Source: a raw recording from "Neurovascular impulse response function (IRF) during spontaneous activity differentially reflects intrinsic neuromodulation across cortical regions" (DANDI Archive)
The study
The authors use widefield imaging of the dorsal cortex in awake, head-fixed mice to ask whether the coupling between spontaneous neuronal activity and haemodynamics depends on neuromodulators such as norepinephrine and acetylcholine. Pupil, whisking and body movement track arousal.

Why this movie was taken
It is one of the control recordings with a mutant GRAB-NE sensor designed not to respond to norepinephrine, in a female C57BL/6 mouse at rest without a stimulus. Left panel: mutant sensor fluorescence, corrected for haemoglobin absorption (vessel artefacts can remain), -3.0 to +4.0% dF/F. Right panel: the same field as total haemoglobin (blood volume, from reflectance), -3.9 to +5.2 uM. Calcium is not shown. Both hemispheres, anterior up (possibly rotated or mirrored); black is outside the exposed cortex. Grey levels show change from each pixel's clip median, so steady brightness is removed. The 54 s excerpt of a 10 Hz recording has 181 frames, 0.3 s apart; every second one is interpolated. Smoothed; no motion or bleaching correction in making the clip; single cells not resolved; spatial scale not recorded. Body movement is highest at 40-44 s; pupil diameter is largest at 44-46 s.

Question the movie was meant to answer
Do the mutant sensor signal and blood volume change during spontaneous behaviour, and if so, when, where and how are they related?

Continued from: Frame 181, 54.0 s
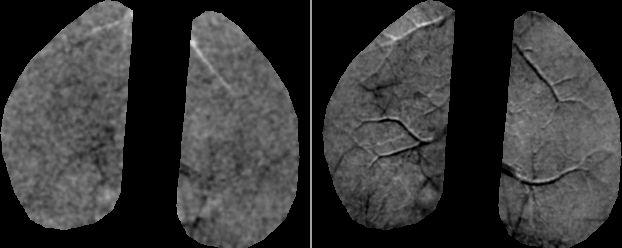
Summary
Pial arteries feed the cortex and midline veins drain it. Arterial smooth muscle sets blood volume under neural, glial and neuromodulatory influence. Total haemoglobin rose and fell together in both hemispheres, with main peaks near 9, 18, 23, 29, 36 and 40 s and troughs near 10, 20, 27.6, 34 and 45 s, probably vasomotion with some blood-pressure contribution. Regional differences, such as medial depletion with lateral sparing at 15.6 s, show that pressure alone did not set volume.

At movement onset (40.8 s) the posterior veins and their tributaries lost signal abruptly, probably through brain displacement and venous compression. Arteries filled strongly by 42.0 s, and medial cortex held most blood at 43.2 s. Most cortex was depleted at 45.0 s, when the pupil was near its largest, and returned close to its median by 49.8–51.3 s. Mutant sensor fluorescence changed throughout, most conspicuously in veins and mirrored medial arcs. Its largest tissue change was a rise of about 2% across both hemispheres from 40.8 to 45.0 s, which decayed as movement ended.

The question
Partly answered. Both signals change at rest and with movement. Blood changes are widespread and strongest along vessels; sensor changes are strongest in midline veins (0.0, 30.3 s), medial tissue (dim at 15.6 s, bright at 29.4 s) and everywhere during movement. Their relation is not fixed. At rest, medial sensor tends to rise with blood (median correlation 0.44), lateral tissue shows none and anterior tissue a weak inverse one; veins flip sign. The movement-related rise persisted while blood swung between about +2 and −2 uM, so residual absorption alone cannot explain it. A similar rise accompanied movement in another clip of this mouse, and in four mutant clips sensor followed pupil size (correlation 0.7–0.9), though not before movement in this one. In other work GFP brightened by about 1% at locomotion onset (PMC12119086). Norepinephrine-like changes can therefore arise without ligand binding, probably from miscorrection, oxygenation, movement, autofluorescence or pH. With one movement bout, true samples 0.6 s apart and no calcium, functional-sensor or ligand test, these causes cannot be separated, nor the mutant proved insensitive.

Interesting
Mirrored medial arcs of sensor signal recur near blood peaks (9.0, 18.0, 29.4, 36.0 s), extending beyond conspicuous arteries; at rest their contrast follows cortical blood volume closely (correlation 0.86). They could reflect activity-linked flavin autofluorescence, pH or regional miscorrection. The pattern is fairly certain, its cause is not. Imaging sensor-free and GFP-expressing mice with calcium or a pH reporter would test this.

The midline veins' sensor signal often turns low before or during refilling (34.8, 48.6 s) and high about 1 s after peak blood volume (30.0, 36.6 s; correlation about 0.7 at rest). This could report delayed venous oxygenation, with moderate confidence given the split between veins at 39.6 s. Multiwavelength oximetry and brief oxygen or carbon dioxide challenges, with motion correction, would test it.

Two short segments of one medial artery emptied repeatedly on their own (near 1.2, 24, 30 and 51 s), and at 50.4–52.8 s depletion went on to the rest of the loop. This could be constriction conducted along smooth muscle or sequential local control. The recurrence is fairly certain; confidence in conduction is low. Two-photon diameter measurements along the artery, with smooth-muscle calcium imaging and gap-junction block, would distinguish these.

